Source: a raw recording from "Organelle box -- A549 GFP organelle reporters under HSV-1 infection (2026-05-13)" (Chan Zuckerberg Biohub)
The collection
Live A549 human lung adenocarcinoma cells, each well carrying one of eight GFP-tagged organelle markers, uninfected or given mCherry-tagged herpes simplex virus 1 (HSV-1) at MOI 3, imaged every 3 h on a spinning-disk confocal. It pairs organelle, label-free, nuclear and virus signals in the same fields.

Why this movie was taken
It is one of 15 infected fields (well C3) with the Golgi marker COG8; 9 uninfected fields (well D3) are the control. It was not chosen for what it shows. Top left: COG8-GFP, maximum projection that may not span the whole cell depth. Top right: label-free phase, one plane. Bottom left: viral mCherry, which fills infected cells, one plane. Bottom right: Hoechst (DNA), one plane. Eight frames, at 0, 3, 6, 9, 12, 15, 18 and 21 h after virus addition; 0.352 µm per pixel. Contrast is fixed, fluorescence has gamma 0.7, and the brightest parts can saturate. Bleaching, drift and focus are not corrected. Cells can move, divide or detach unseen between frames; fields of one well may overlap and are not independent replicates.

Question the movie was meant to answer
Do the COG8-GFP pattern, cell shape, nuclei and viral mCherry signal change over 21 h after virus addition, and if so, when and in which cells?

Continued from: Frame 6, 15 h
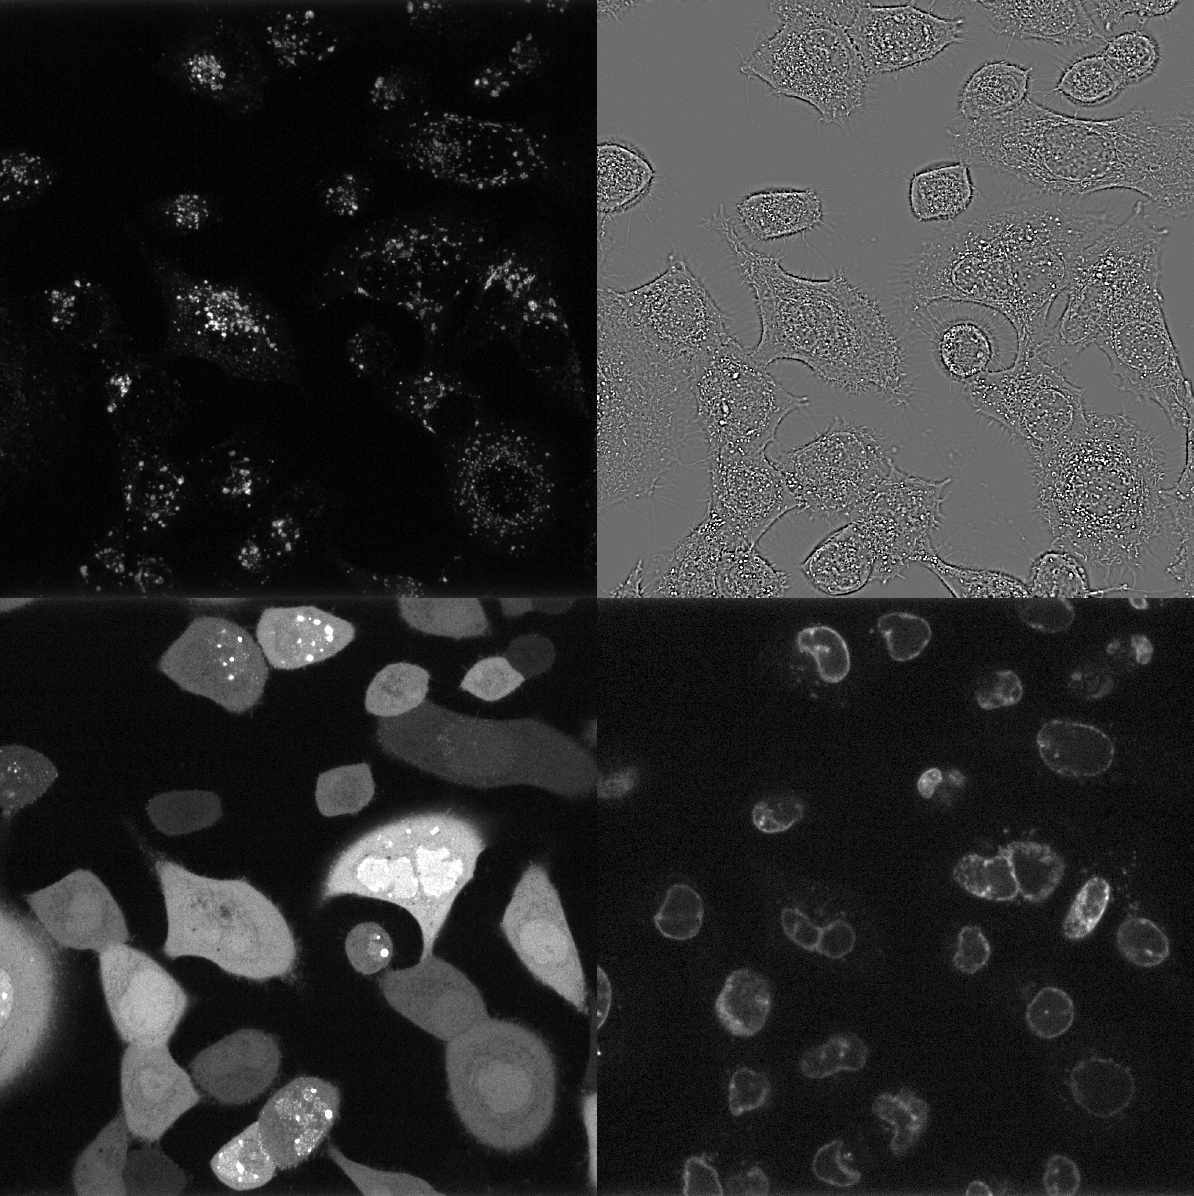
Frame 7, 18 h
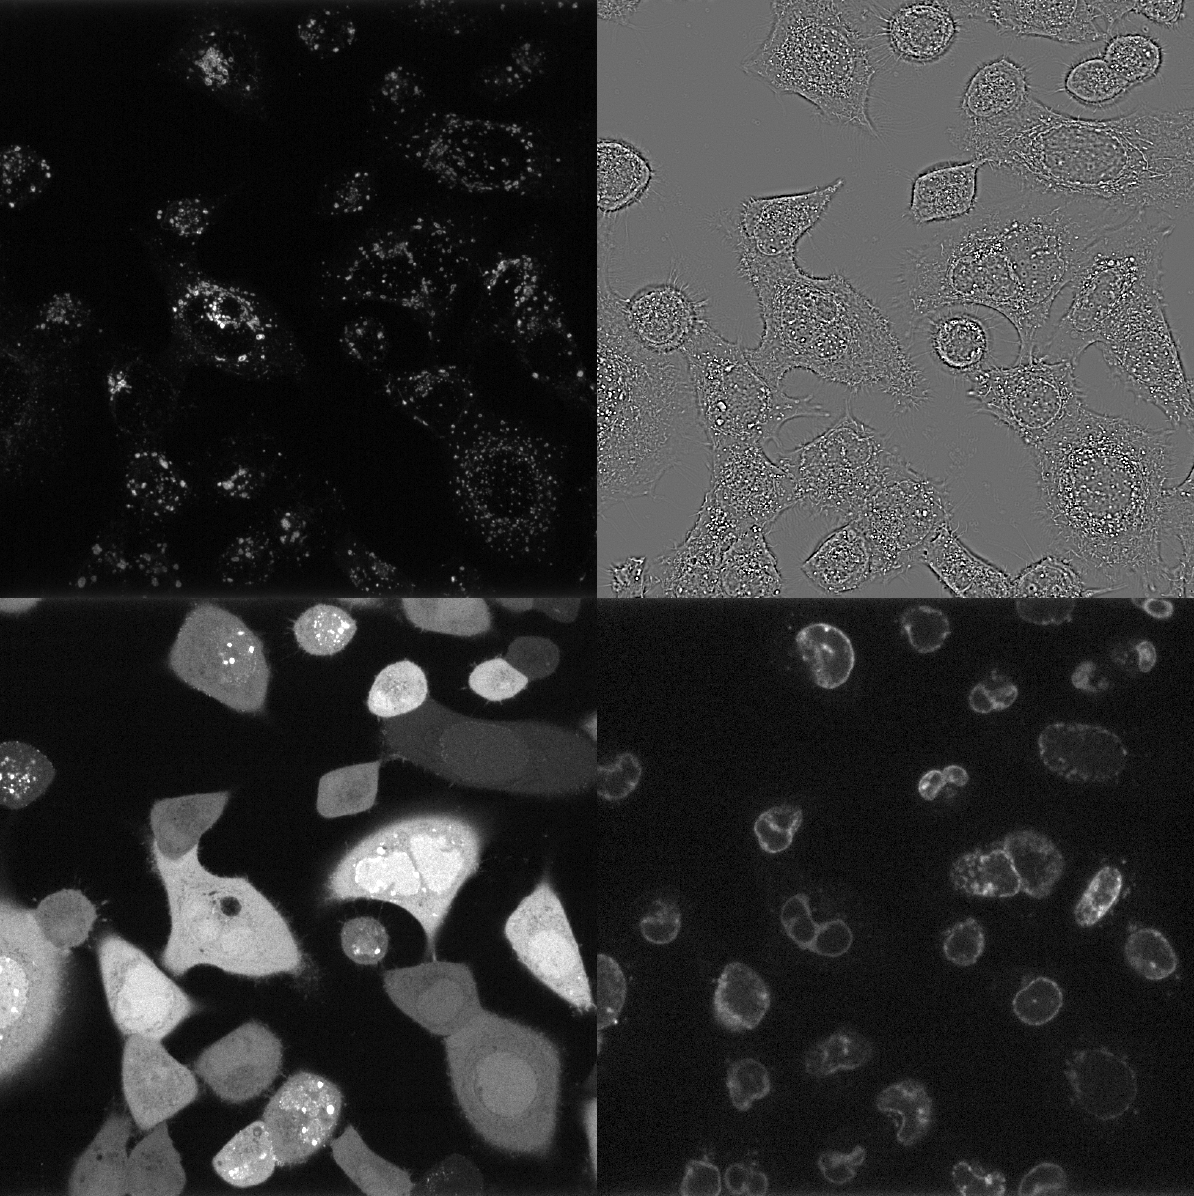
Late infection continues to remodel the cells without destroying them. In the binucleate cell, a round, mCherry-free vacuole about 7 µm wide has grown beside the nuclei where only small voids lay at 15 h, and coarse COG8 elements now surround it. Fused or swollen endosomal or Golgi membranes could produce this; COG8 at its edge could also be Golgi merely pushed aside.

Nuclei keep enlarging: the outlines of the large upper and lower large cells' nuclei reach about 560 and 500 µm², from about 460 and 410 µm² at 15 h, as expected if replication compartments are still expanding. Nuclear mCherry enrichment holds rather than rises, at roughly 1.4 times the cytoplasm in both, even though the large upper cell's expression is weak. The fused cell's nuclei remain separated by a thin gap, so their cytoplasm may be shared but their nuclei have not merged.

Two more infected cells round up on retraction fibres: the upper punctate cell and the top of the left-hand chain, whose nucleus shrinks. The rounded cell beneath the fused cell keeps its nuclear rim and regains clearer COG8 puncta, which weakens my 15 h reading of late injury.

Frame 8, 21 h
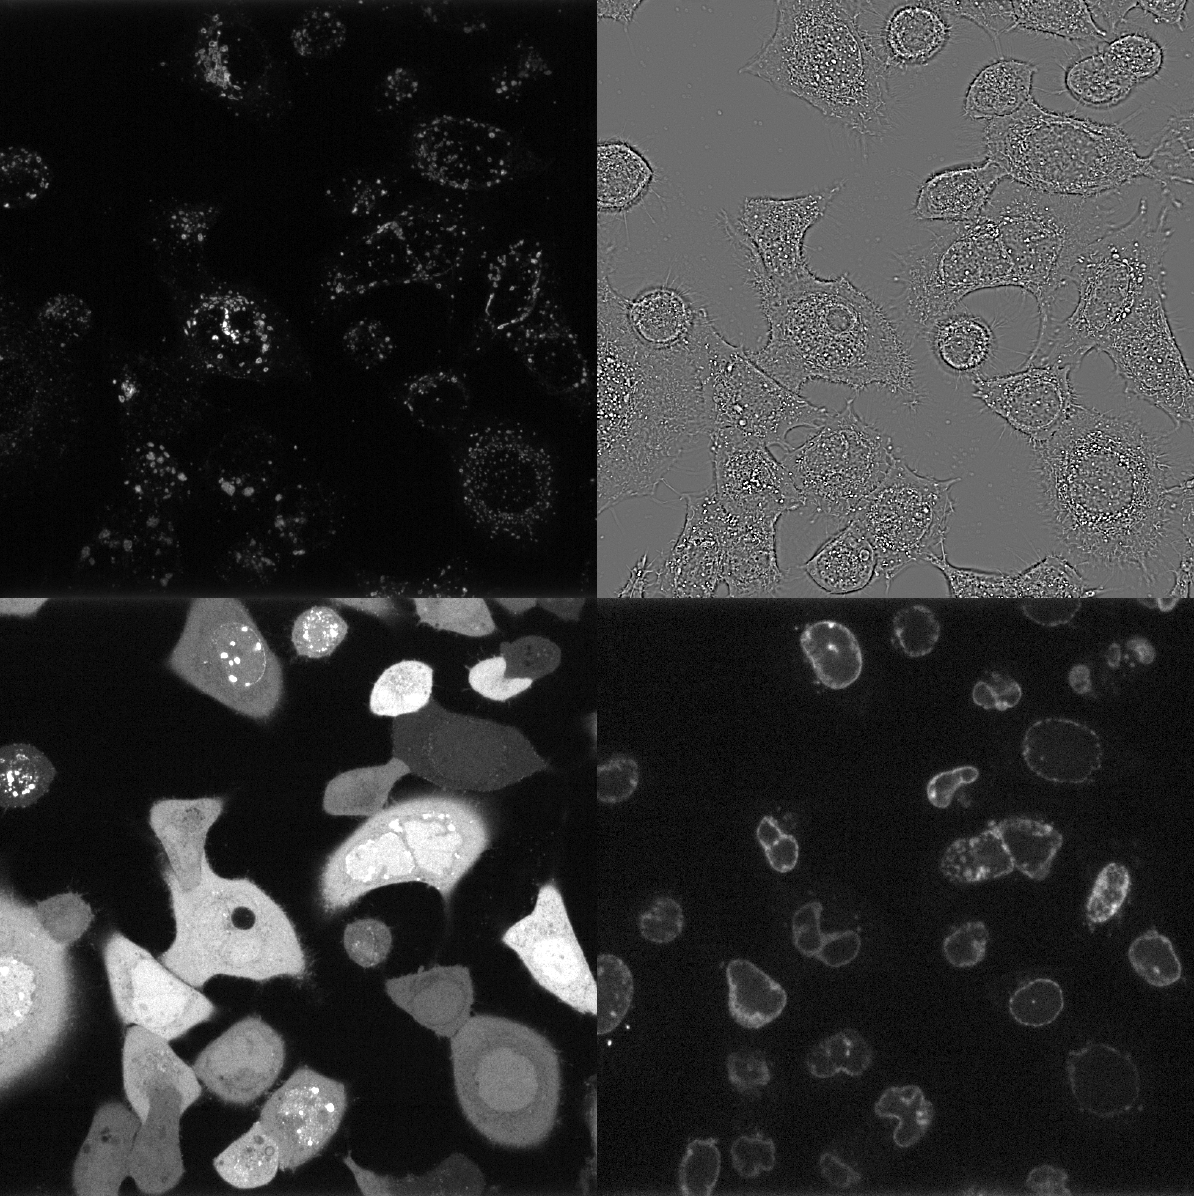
Late infection now looks more like continued remodelling than collapse. In the uppermost spread cell, the intranuclear mCherry puncta enlarge and mCherry newly outlines one side of the nucleus. Its chromatin is already a thin Hoechst rim, yet COG8 stays gathered in a coarse band beside the nucleus. Nuclear remodelling can therefore advance without full Golgi dispersal.

The binucleate cell's vacuole widens to nearly 9 µm, but COG8 forms a bright strand between vacuole and nuclei and globules spread well beyond it, so I cannot call it a Golgi-derived compartment. COG8 strands also lie between the fused cell's still-separate nuclei and along the nucleus to its right. Swollen nuclei may be squeezing the fragments into lines; partial re-linking is also possible.

The large upper cell retracts its margin, drawing its scattered COG8 around a rounder nucleus with little mCherry. Meanwhile the small cell between it and the fused cell spreads again. Several cells remain rounded, but none visibly lyses. Uninfected fields at this time hold flat, crowded cells whose COG8 is still mostly compact clusters, crescents or ribbons, so the widespread dispersal here exceeds normal variation.

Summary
HSV-1 replicates in the nucleus and uses host membranes to envelop capsids, so infection can reorganise both nucleus and Golgi. At 0 h most cells hold COG8 in compact clusters, crescents or ribbons, and no mCherry is detectable. Between 3 and 6 h, before or as weak mCherry appears, many cells round or retract and some Golgi breaks into puncta. From 9 to 12 h mCherry rises in most cells, Hoechst thins to a nuclear rim, consistent with expanding replication compartments, and COG8 scatters widely: separate COG8 elements in the field rise from about 50 at 0 h to 300 at 12 h and over 400 at 21 h. Through 15–21 h nuclei enlarge, roughly doubling in outline area in the two large cells since 0 h, and COG8 remains mostly fragmented. The order differs between cells: one loses its COG8 loop by 15 h while its chromatin is still textured, whereas the uppermost spread cell has advanced nuclear remodelling and a gathered COG8 band at 21 h. Rounding is often reversible, and no cell visibly lyses, so infection remodels these cells rather than simply destroying them.

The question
Largely answered. All four features change. Shape changes first (3–6 h), including in cells without detectable mCherry. mCherry is weak at 6 h in the probable fused cell, the two lower rounded cells and a few others, and covers most cells by 12 h. COG8 breakup starts around 6 h and is widespread by 12–15 h, as in the lower large cell and the large upper cell. Hoechst margination is clear in several nuclei at 9 h and many at 12 h. The frames at 0, 6, 12 and 21 h show this best. Three uninfected fields keep mostly compact COG8 through 21 h (about 60–75 elements at 0 h, 95–105 at 21 h), scattering it chiefly in dividing cells; their cells stay mostly flat, keep dividing and fill their gaps, while no division is seen here after 0 h. A second infected field changes like this one. Dispersal and widespread rounding therefore go with infection. COG8 dimming is less certain: the total here falls to about a third, but in uninfected fields signal per nucleus also drops as cells multiply. The cause inside each cell is not shown: breakup tracks reporter level poorly and three-hour gaps hide the order. In other infected cells viral ICP0 dismantles microtubules (PMC2882321) and Src–dynamin signalling fragments the Golgi (PMC5572415); nothing here reports either.

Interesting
1. The uppermost spread cell goes from a crescent through rounding and faint COG8 (6 h) to puncta (12 h) and a coarse band (21 h), while viral puncta enlarge. Its Golgi may regather when adhesion returns. Moderately sure, since depth and cell identity matter. Test: faster full-depth imaging with microtubule and cis/trans-Golgi markers.

2. The cell to the right of the fused cell shows no clear mCherry of its own and keeps bright, textured chromatin, yet its compact COG8 becomes globules (12 h), then strands (21 h). This weakens my idea that swollen nuclei squeeze fragments into lines. It could be abortive infection or a bystander response. Fairly sure of the pattern, though an infected cell overlaps it at 9–12 h; not sure of the cause. Test: stain ICP4 and viral DNA; compare inactivated virus.

3. The fused cell becomes strongly mCherry-positive early, and both nuclei fill together by 12–15 h. Shared cytoplasm may pool viral proteins. Fusion is probable, not proven. Test: mix differently labelled cells, with or without gB-deficient virus complemented for entry.

